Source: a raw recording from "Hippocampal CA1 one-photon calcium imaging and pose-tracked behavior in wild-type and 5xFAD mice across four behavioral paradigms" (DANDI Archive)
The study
The collection covers 201 sessions from 47 wild-type and 5xFAD mice in open fields and a contextual fear task. It was made for asking how CA1 cells represent place, movement, objects and context across days, genotypes and treatments.

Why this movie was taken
It is one of many recordings, not chosen for its content. Wild-type female H39, 8 months old, moves freely in a 44 x 44 cm arena with four fixed objects, day 1 of 4; no drug is mentioned. A head-mounted miniscope views dorsal CA1 through a GRIN lens; viral GCaMP6s brightens as calcium rises. Left: fluorescence. Right: local rise above each pixel's 30th percentile, diffuse background removed, black 0 to white +43.5%; field-wide changes show only on the left. 178 frames, about 0.34 s apart (10 raw frames averaged), 0-59.43 s, starting 165 s into the session; 2.53 µm per pixel. Motion-corrected, lossy video; bleaching uncorrected. The animal is not shown. Scored: object 1 at 7.0-8.0 s; object 4 at 17.2-18.5 and 25.2-26.3 s; object 2 at 31.3-31.9 and 41.7-42.6 s; rearing at 38.7-39.6 and 56.1-56.7 s. Mean speed 1-6 cm/s.

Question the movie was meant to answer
Which spots change brightness, when, and does any change accompany the animal's position, speed, rearing or object visits?

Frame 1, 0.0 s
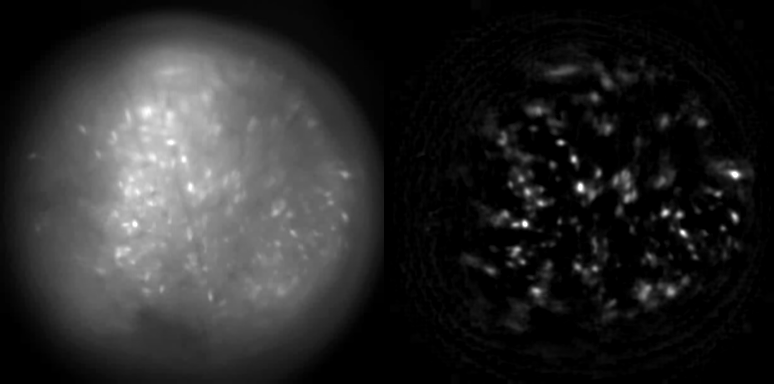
The pyramidal cell layer of dorsal CA1 lies under the lens, and its neurons report their own firing through GCaMP6s. Spikes open voltage-gated calcium channels, the indicator binds the calcium that enters, and fluorescence jumps, then decays over a second or more, so each flash is a smoothed trace of a burst rather than single spikes. The compact spots are about the size of somata, while the hazy patches are probably deeper or out-of-focus cells and neuropil, and the dark streaks are probably blood vessels. Most spots are probably pyramidal cells, but the CAG promoter is not specific to them, so some may be interneurons. CA3 and entorhinal inputs drive these cells while local interneurons keep firing sparse; in other work, many fire only in particular places or near particular objects. The recording asks which cells become active as H39 explores, visits objects and rears.

At this moment many cells across the field sit above their own low level at once. One near the centre, one at the edge of the field and several scattered singles are strongest, with a looser cluster of moderately raised cells beside the central one. That could be a widely active population, but uncorrected bleaching would also lift early frames above a 30th-percentile baseline. No object visit or rear is scored now, and one frame cannot show which cells are rising or decaying.

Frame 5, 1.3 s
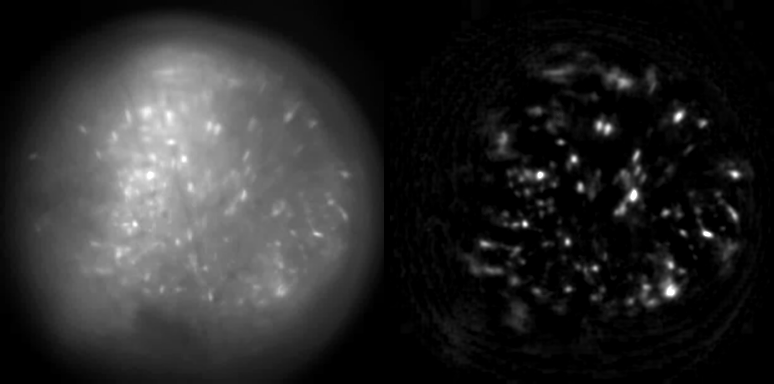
CA1 activity is passing from one set of cells to another, with new bursts beginning while older calcium is still being cleared. The strongest central cell of the first frame fades steadily over the 1.3 s, as does the bright cell at the field's edge, consistent with slow calcium extrusion and GCaMP6s unbinding after firing stops.

Recruitment is staggered. One cell above the centre rises by 0.3 s and its immediate neighbour follows by 0.7 s. A cell in the loose central cluster climbs to become one of the brightest by 0.7 s, and others farther out join between 0.7 and 1.3 s. Each gains most of its brightness within one to three frames. Bleaching cannot produce such rises, so real firing accounts for at least part of the widespread early signal.

The adjacent pair may share input, but the other recruits are scattered. No object visit or rear is scored, so these cells could be following position or movement, or firing in a spontaneous network event; the frames cannot distinguish these.

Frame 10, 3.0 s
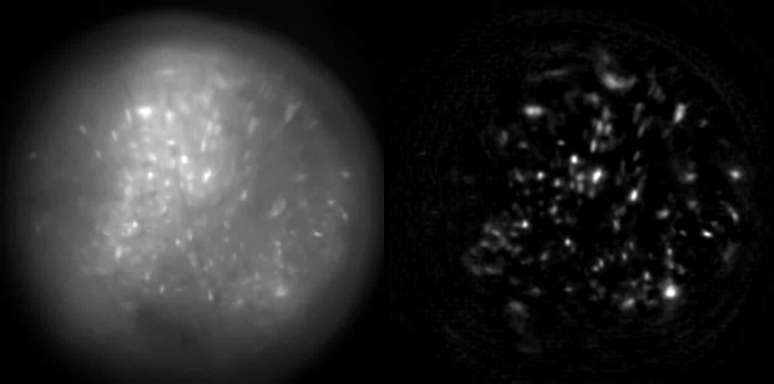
A new group of CA1 cells is taking over near the centre while the earlier bursts run down. The adjacent pair above the centre, recruited in staggered order, now fades together over about 1.5 s, as expected if both have stopped firing and are clearing calcium. The strong cell from the loose central cluster and its neighbours also dim, though more slowly.

Recruitment again has different tempos. An upper cell climbs gradually from about 2.0 s to 2.7 s, probably through continued spiking, while a cell near the centre is faint at 2.7 s and among the brightest by 3.0 s, suggesting an abrupt burst. Several weaker neighbours brighten beside it, and others just below the fading pair. The raw haze around them also brightens, so neuropil or out-of-focus cells may be contributing, and shared excitatory input is a plausible cause.

One cell near the lower edge stays bright throughout, which probably needs repeated firing. No object visit or rear is scored; place or movement coding remains untested.

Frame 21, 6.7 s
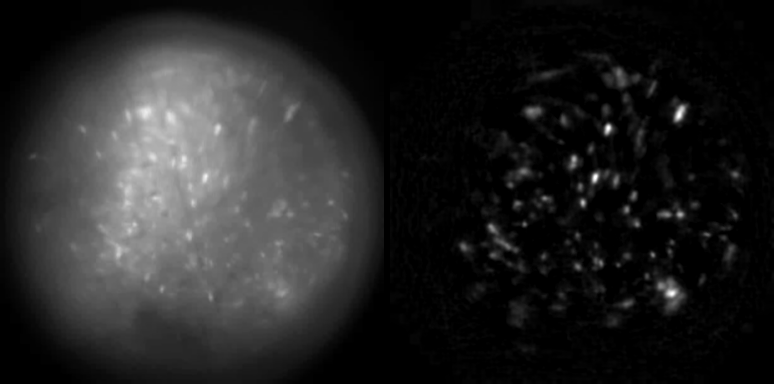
Some CA1 cells fire a second burst while others run down, so activity moves on without simply passing from old cells to new ones. The central cell strengthens further by 3.7 s and holds to about 5 s, then begins to fade, with about three-quarters of its signal left at 6.7 s, which fits continued spiking followed by slow calcium clearance. The bright cell beside it declines earlier, so the group is not switching off as a unit.

Other cells peak in sequence. A patch near the lower edge of the field builds to about 4.7-5.4 s. The first cell of the adjacent pair above the centre, still partly raised from its burst near 0.7 s, jumps again between 4.0 and 4.7 s and peaks near 5.4 s without its neighbour, so the two were only briefly in step. An upper cell nearer the edge, already active, climbs to its own maximum around 6.0 s. Staggered peaks could reflect the mouse crossing successive place fields, or internally generated sequences; without its path, neither is established.

The persistent lower cell finally dims by 6.7 s, suggesting its firing has slackened, and the raw haze also falls. Object 1 is scored only from 7.0 s, so these changes precede the visit, though approach could contribute.

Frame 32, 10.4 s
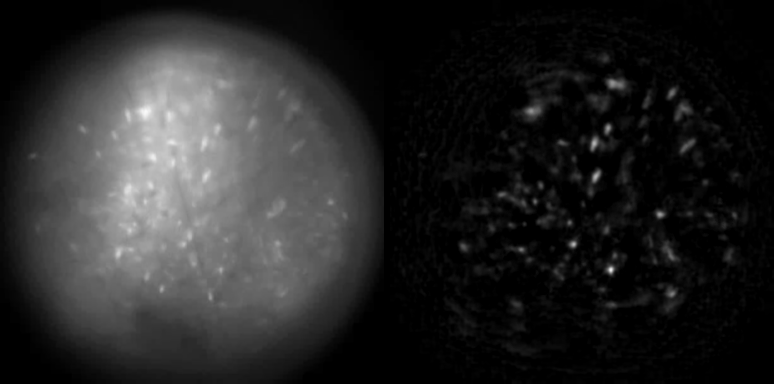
CA1 hands activity to a new set of cells around the object 1 visit (7.0-8.0 s), while the upper cells and the lower cell of the previous sequence keep clearing calcium. During the visit, a cell on the far side of the central cluster and a small group beside the bright central cell rise by 7.4 s, then fade over the next second or two. These are candidates for object-related firing, but one visit cannot separate object from place, speed or chance; the mouse is scored as reaching the wall at 7.2 s.

Other bursts follow the visit. A lower central cell appears at 8.1 s and is still strengthening at 9.7 s, probably through repeated spiking. The central cell, waning by 8.1 s, brightens again at 9.1 s as a previously faint cell above it flares, suggesting shared input to both. A cell toward the edge joins by 9.7 s.

By 10.4 s most of these are weaker. Local signals are sparser although the raw upper haze is brighter, so neuropil activity may be rising, or a small focus shift may contribute. The mouse also moves faster after the visit, averaging 6 cm/s at 8-10 s, so movement may drive part of this change.

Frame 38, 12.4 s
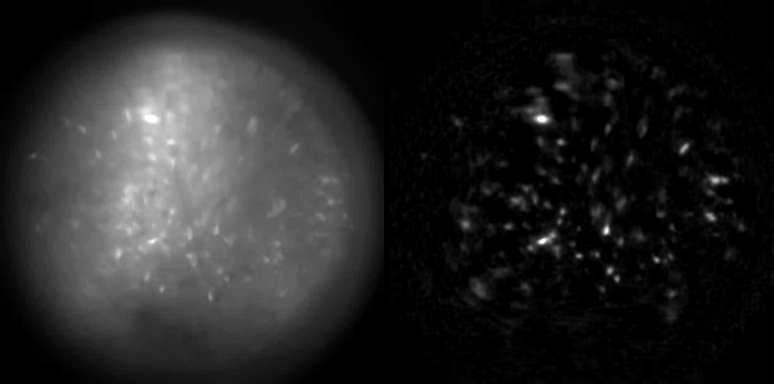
CA1 activity passes to another scattered set of cells as the three elongated cells above the centre lose most of their calcium signal over about 1.5 s, the gradual run-down expected once firing slackens. A central cell rises from 10.7 s and stays bright from about 11.4 s, probably through repeated spiking, while the lower central cell that had fired since 8.1 s finally dims after 11.4 s. Near the field's edge, one cell peaks around 11.4 s and its neighbour only by 12.4 s, so even nearby cells are recruited separately.

The strongest new burst comes from an upper cell that climbs steeply from 11.8 s. A second signal, below and to one side of the centre, brightens over the same period; its elongated shape could be adjacent cells firing together or a soma with a process. Their distance apart argues against purely local drive.

No visit or rear is scored, so position or speed tuning and internally generated activity remain possible. The raw upper haze falls again.

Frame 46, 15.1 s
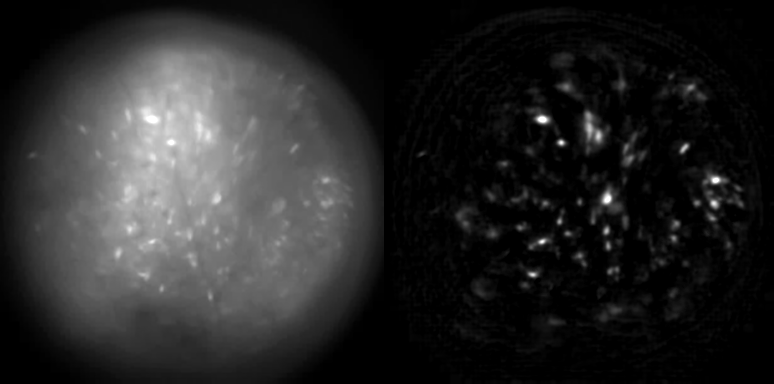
CA1 goes from slow turnover to an abrupt, field-wide brightening with fresh bursts in several cells. Until 14.1 s the upper cell stays bright, probably through repeated spiking, while a small neighbour below it climbs by 13.4 s and holds. One cell in the field-edge group also strengthens and persists. The elongated signal below the centre gradually dims.

Between 14.4 and 14.8 s, raw fluorescence rises by about 7% over the whole field, the largest single step so far, and even the dark rim brightens in proportion. Against this, an elongated cluster above the centre, a cell at the centre and several companions of the field-edge cell brighten, and a lower cell joins them at 15.1 s. About nine cells rise steeply, no more than would coincide by chance given how often these cells fire, so a special network event in the somata is not established.

The field-wide step could be neuropil activity scattered through the tissue, a change in blood volume, or movement of brain or lens. Cells that never fire keep their sharpness across the step, which argues against a large focus shift. The mouse leaves the centre zone at 14.2 s and enters a corner at 14.7 s, so a change of place or movement accompanies it. Object 4 is scored only from 17.2 s.

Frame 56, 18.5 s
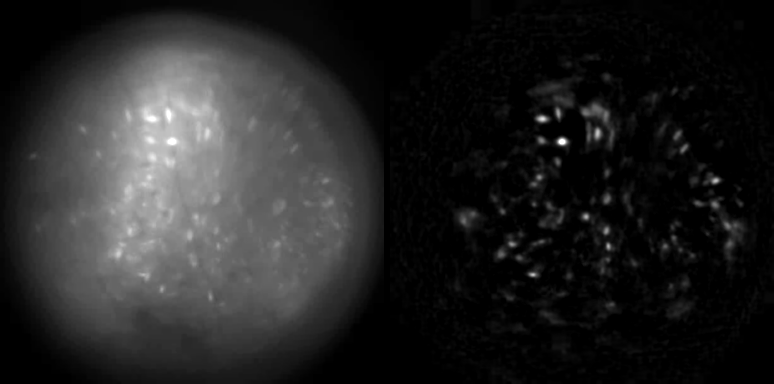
CA1's recent bursts separate into cells with different time courses, and much of its activity is waning by the end of the object 4 visit (17.2-18.5 s). The central cell and the field-edge group fade gradually, whereas the small cell below the bright upper one strengthens by 16.1 s and stays bright to 18.5 s, probably through repeated spiking that replaces cleared calcium.

Recruitment continues before the visit: a cell below the centre flares within one or two frames at 15.1-15.4 s, peaks around 16.1 s, then loses half its signal in about 2.4 s, close to simple calcium clearance. Another near the centre peaks at 16.5 s. The elongated cluster, probably several neighbouring cells or processes, is strongest around 16.1-17.1 s, then weakens. The raw haze also rises and then falls, suggesting that neuropil or out-of-focus activity follows the same population swing.

Because these peaks precede contact, approach, position or speed could explain them as readily as the object; the mouse is scored in a corner from 16.1 s until after the visit. During the visit, new brightening is modest: a cell beside the upper one appears by 18.5 s, when a shape change above the cluster may reflect slight tissue movement.

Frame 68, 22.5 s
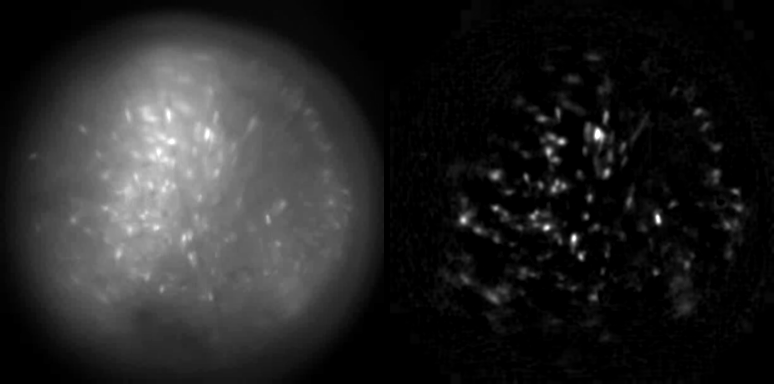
CA1 now produces the most clearly coincident recruitment since the opening second, followed by a second, slower set, after the object 4 visit ends. An adjacent pair below the centre starts rising by 19.1 s and is strong by 19.5-19.8 s, when an elongated cell off to one side and a cluster on the opposite side also flare. About 14 cells rise steeply within two frames, more than expected if they fired independently, so shared excitation or a brief release from inhibition is plausible. The upper cell of the pair and the elongated cell hold beyond a passive decay, suggesting further spikes. The pair then dims and the cluster fades sooner, but the elongated cell is still bright at 22.5 s.

The second set builds more slowly. The main cell of the elongated cluster above the centre, active at 14.8-18.5 s, fires again from 20.5 s and stays bright, a lower companion peaks around 21.2-21.8 s, and smaller cells nearby join by 22.5 s. Meanwhile the small upper cell active since 13.4 s only begins to dim.

Thin streaks beside the upper group from 21.8 s may be processes or vessel edges exposed by slight tissue movement. The mouse leaves the corner at 18.6 s and is scored in the centre zone from 18.7 s, so leaving the object, the new place or movement are all candidates; the next object 4 visit offers a test of repeatability.

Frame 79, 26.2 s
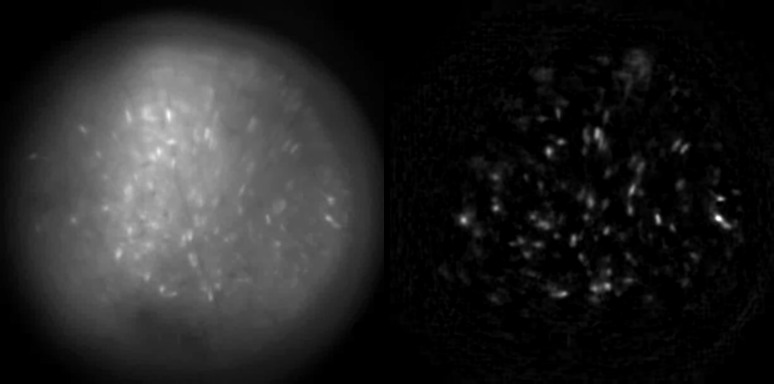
CA1's second post-visit set reaches its peak and runs down as other cells take over during the return to object 4 (25.2-26.3 s). The bright cell above the centre and its immediate neighbour are strongest together around 23.2-23.8 s, then fade over more than two seconds, as do the cells clustered below and to one side. Both had also brightened together around 15-17 s, so this small group has been recruited twice, which suggests a shared input; the mouse was near a corner the first time and in the centre zone the second, so a single place does not explain it.

Two separate cells between the centre and the edge become strong by 23.8 s, before contact. One then fades while the other holds and gains a neighbour by 25.5 s. During the visit, a chain of elongated signals beside the centre, an edge cell and a group near the lower border strengthen. The edge cell reaches its plateau at 26.2 s, though its group was already rising at 24.8 s.

The few cells that rose steeply during the first object 4 visit do not do so again, so object tuning remains unsupported, though with so few responders this is a weak test. Compact signals dim broadly as the older bursts clear.

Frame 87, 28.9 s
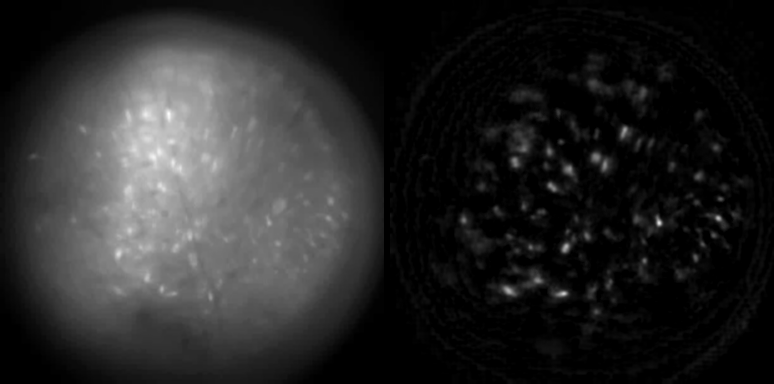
CA1 activity passes to new cells after the mouse leaves object 4, first in a compact central burst and then more widely. The edge cell that peaked around the end of the visit loses calcium over more than two seconds, and the elongated chain beside the centre fades with it.

An adjacent pair above the centre is barely raised at 27.2 s, strong by 27.5 s and brightest at 27.9 s, then dims. This fits a brief burst under shared input. A lower cell rises alongside and fades more slowly, while an upper cell brightens by 27.9 s and holds, probably through continued spiking.

By 28.5-28.9 s, recruitment spreads to a cell at the lower border, two cells above the centre and many small cells near the edge. A cell between centre and edge, waning at 27.9 s, brightens again. Stronger rim rings and diffuse upper patches suggest tissue or focus movement, so the weaker gains are uncertain. Object 2 is scored only from 31.3 s; changing position or speed remains possible.

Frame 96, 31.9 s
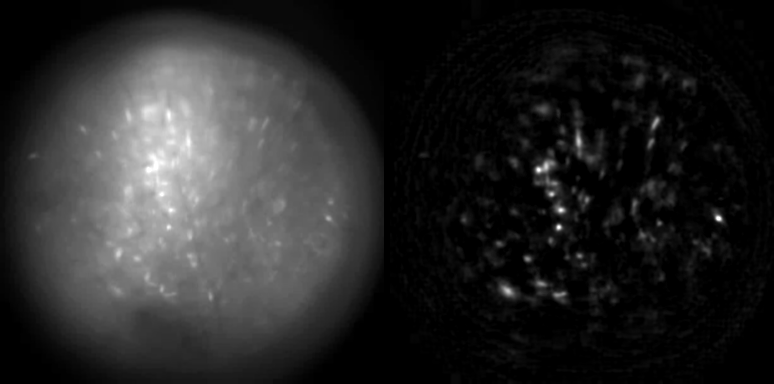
CA1 activity moves from the lower border to a chain of cells beside the centre as the mouse reaches object 2 (31.3-31.9 s). The adjacent pair above the centre and the elongated cell near it lose most of their signal by 30.9 s, as expected once firing slackens. At the lower border, three neighbouring cells overlap but peak separately: one is strongest around 29.5-29.9 s and the middle one around 30.2-30.9 s, while the third holds through 31.9 s. Shared input with different spike timing could explain this.

The edge cell that had been bright at the end of the object 4 visit fires again by 30.6 s and persists, so its rise precedes contact. In the chain, part of a cluster is already rising at 30.6 s, but one cell within it and two compact cells below become bright only during the visit, by 31.9 s. A cell well below the centre, one of the pair that burst after the first object 4 visit, also brightens modestly. These are the better object 2 candidates, testable at the 41.7 s visit.

The mouse enters the centre zone at 31.4 s, just as contact begins, and averages 5-6 cm/s, so place and movement change together with the object. New streaks above the centre hint at slight tissue movement, but cells that do not fire stay equally sharp, so focus alone is unlikely to explain these rises.

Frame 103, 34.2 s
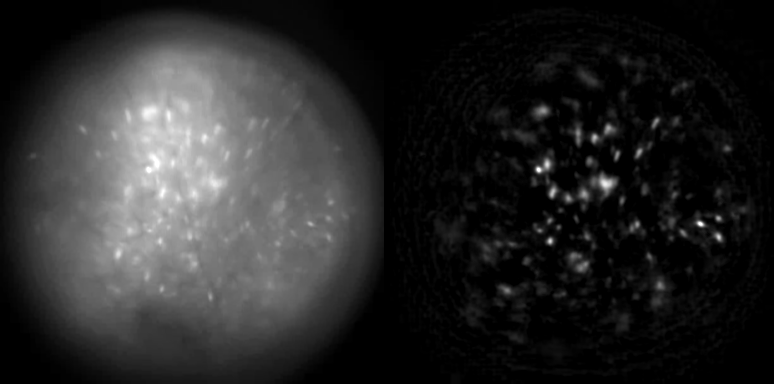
CA1 firing moves off part of the chain beside the centre and spreads to a broader set once the mouse leaves object 2. The two compact cells that brightened during contact start dimming by 32.6 s and have lost more than half their signal by 33.9 s, losing half in only 1.3-1.7 s, so they probably stopped firing almost at once. Their brief signal fits visit-related firing, but also a place field crossed in passing, so they remain candidates only. The cluster cell recruited with them stays bright to 34.2 s, well after contact, which fits the object less well.

A cell just above the compact pair flares at 32.6-32.9 s and then fades, while the lowest cell in the chain peaks around 33 s. Neighbours therefore fire at different times, with no orderly wave along the chain.

By 33.6 s, cells above the centre, a cell in the edge group and many small cells near the centre have brightened. A broad central patch, probably several overlapping cells or neuropil, keeps building to 34.2 s. The mouse averages about 6 cm/s and is scored in the centre zone until 34.2 s, so movement or the place it is crossing could supply the drive. A diffuse, ring-like patch below the centre at 34.2 s may reflect a focus shift. The lower-border group runs down.

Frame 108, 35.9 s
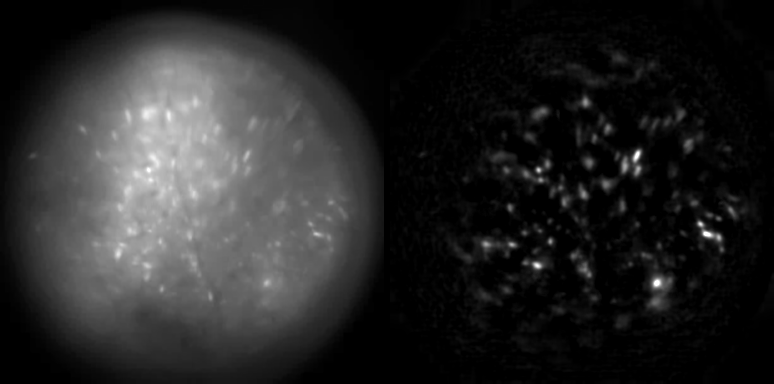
CA1 activity leaves the broad central patch and builds in a few separated cells during a stretch with no scored visit or rear. The change follows a move from the centre zone to the wall, scored from 34.2 s, so place is one candidate. The patch peaks at about 34.6 s and fades over more than a second, as does the compact pair to one side of it, consistent with calcium clearance after firing slackens.

An elongated cell above and beside the patch brightens sharply by 34.9 s and stays strong to 35.9 s; since these signals take seconds to clear, one burst could account for that. One neighbour just below it joins from 35.3 s and another by 35.9 s, so shared input may be reaching them with different spike timing. In the edge group, a second cell strengthens from 34.6 s and overtakes its neighbour.

A lower cell climbs more gradually from within a diffuse patch, becoming compact and intense by 35.6-35.9 s. Firing probably dominates, because cells that do not fire keep the same sharpness. A single crossing cannot establish place or speed tuning.

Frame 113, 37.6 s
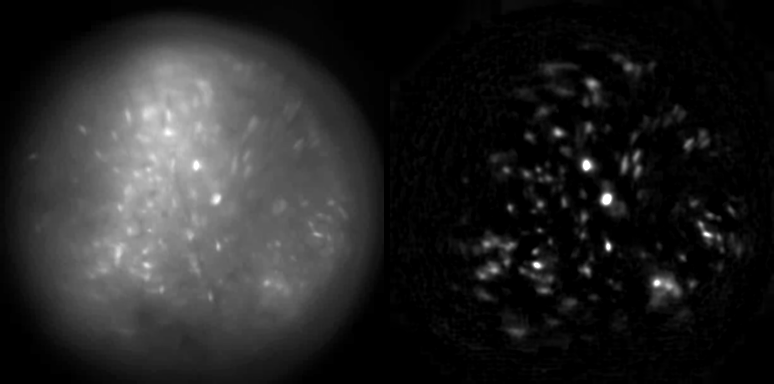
CA1 activity concentrates in three compact cells along a line through the centre of the field, which switch on almost together. The middle one goes from weak at 36.3 s to intense by 36.6 s. The cell above it brightens in the same step and strengthens to about 37.3 s, while a smaller cell below is already strong at 36.6 s. Such a steep rise probably reflects a burst of closely spaced spikes, and shared input could explain the close timing. The middle and lowest cells are not new: both fired within about half a second of each other at 14.8-15.4 s, when the upper cell was silent. Two of the three have thus been recruited together twice, but the trio is not a fixed assembly.

All three are still bright at 37.6 s, through further spiking or simply slow GCaMP6s decay. They also stand out in raw fluorescence, so a focus shift is an unlikely main cause.

The elongated trio hands over internally, its first cell dimming as its neighbour peaks around 36.3-36.6 s, before all three fade. The edge group also declines, and the lower cell weakens within its diffuse patch.

The onset precedes the scored rear (38.7 s) by about two seconds, so rearing itself did not trigger it. The mouse is by the wall and slow, about 1 cm/s, so fast running is not needed.

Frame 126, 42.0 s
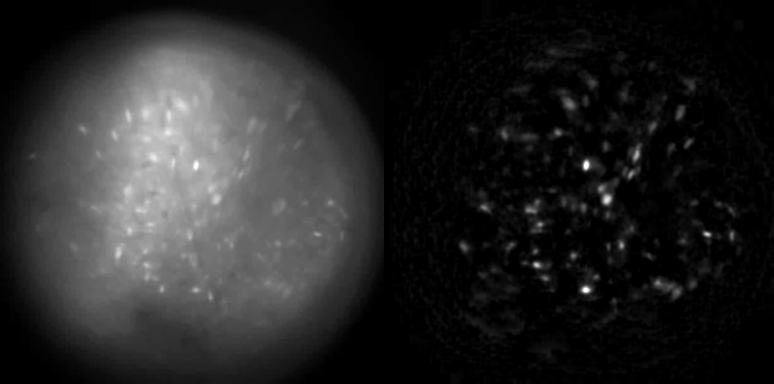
CA1's three-cell burst winds down at different rates while neighbouring groups are recruited around the rear (38.7-39.6 s). The smallest, lowest cell has lost about half its signal by 40 s and most of it by 42.0 s. The middle one has also been declining since about 37.6 s, at a rate close to simple clearance, although it looks bright until 41.6 s. Only the upper one truly holds: it sags slightly during the rear, then rises again to about 41.0 s, which requires fresh spikes. A shared onset did not mean shared duration.

In the elongated group, one cell brightens by 37.9 s, before the rear. Its lower neighbour rises only at 39.3-40.0 s, as the rear ends and the mouse enters the centre zone; both fade by 42.0 s. Of an upper pair toward the edge, one cell peaks during the rear but had already peaked around 36.6-37.3 s, and the other climbs through the rear to peak at 40.0 s, after it. They are only loose rearing candidates, to check at 56.1 s. A lower-border cell appears by 40.0 s and persists, preceding object 2 contact (41.7 s).

Just into that visit, no strong new compact pair has appeared, but contact lasts until 42.6 s. A streak beside the middle cell from 39.6 s could be a process or tissue movement.

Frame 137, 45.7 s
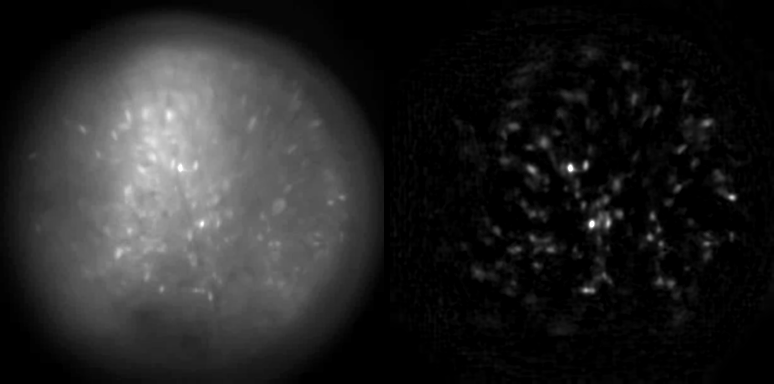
CA1 hands its strongest activity to two new central cells after the object 2 visit ends (42.6 s). One below the centre is faint at 43.6 s and intense by 44.3 s, then holds to 45.7 s, with weaker neighbours joining beside it. The other appears next to the long-lived upper cell at 44.3 s and overtakes it by 45.0 s. Both remain separately visible, so this is recruitment of a neighbour rather than tissue displacement, perhaps through shared input with different spike timing. The upper cell finally weakens after about seven seconds, and the lower-border cell also runs down.

During contact, a small cluster to one side of the centre and a compact cell below it brighten; all then fade. The cluster was silent at the first object 2 visit, and the compact pair that was bright then stays near baseline now, which argues against object tuning of either. The single cell below is the exception, rising within contact both times. Yet it was brightest around 19.8 s, with no contact, and one repeat is about what chance would give. Both visits also fell in the centre zone, so place is an alternative.

An edge cell strengthens by 44.3 s. Thin streaks below the centre and the sharpening vessel-like line suggest slight tissue or focus movement, making the weaker gains uncertain; position or speed could drive the later firing.

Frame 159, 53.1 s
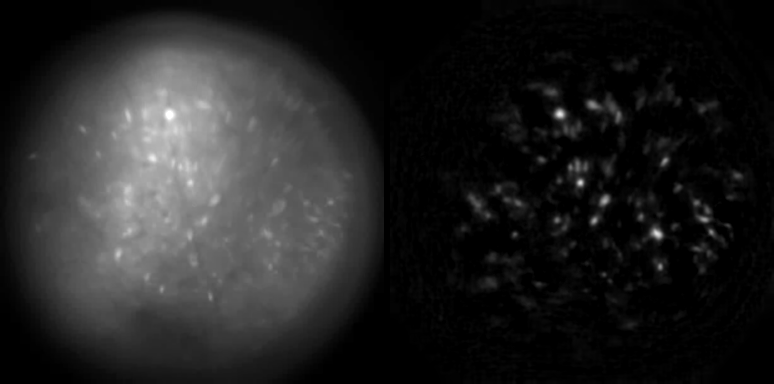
CA1 recalls a cell from an earlier ensemble, this time alone. As the cell below the centre dims, the middle cell of the 36.6 s trio, not quite back to baseline, fires again and is intense by 46.7-47.0 s. It stays intense at 48.0 s, then fades over several seconds, suggesting a strong burst followed by calcium clearance. This is its third burst, after 14.8 s and 36.6 s. The lowest cell of the trio stays silent and the upper one keeps decaying, so whatever input they shared earlier no longer recruits them together. All three bursts began with the mouse outside the centre zone, but three events are too few to show place tuning. An edge cell and a lower cell on the opposite side also strengthen, then weaken. The cell recruited beside the upper one at 44.3 s keeps brightening to about 48 s and remains bright for some six seconds, again implying repeated spiking.

Below the centre, a close neighbour of the earlier cell, about 10 µm away, takes over at 50.7-51.7 s and wanes by 53.1 s. A distant upper cell flares by 51.7 s and holds, clearly in raw fluorescence too.

By 53.1 s another cell between centre and edge is bright, but parallel streaks and the fading vessel-like line suggest slight tissue or focus movement, so newly seen weak signals are less certain. No visit or rear is scored, and the mouse stays by the wall until 52.0 s, then in a corner.

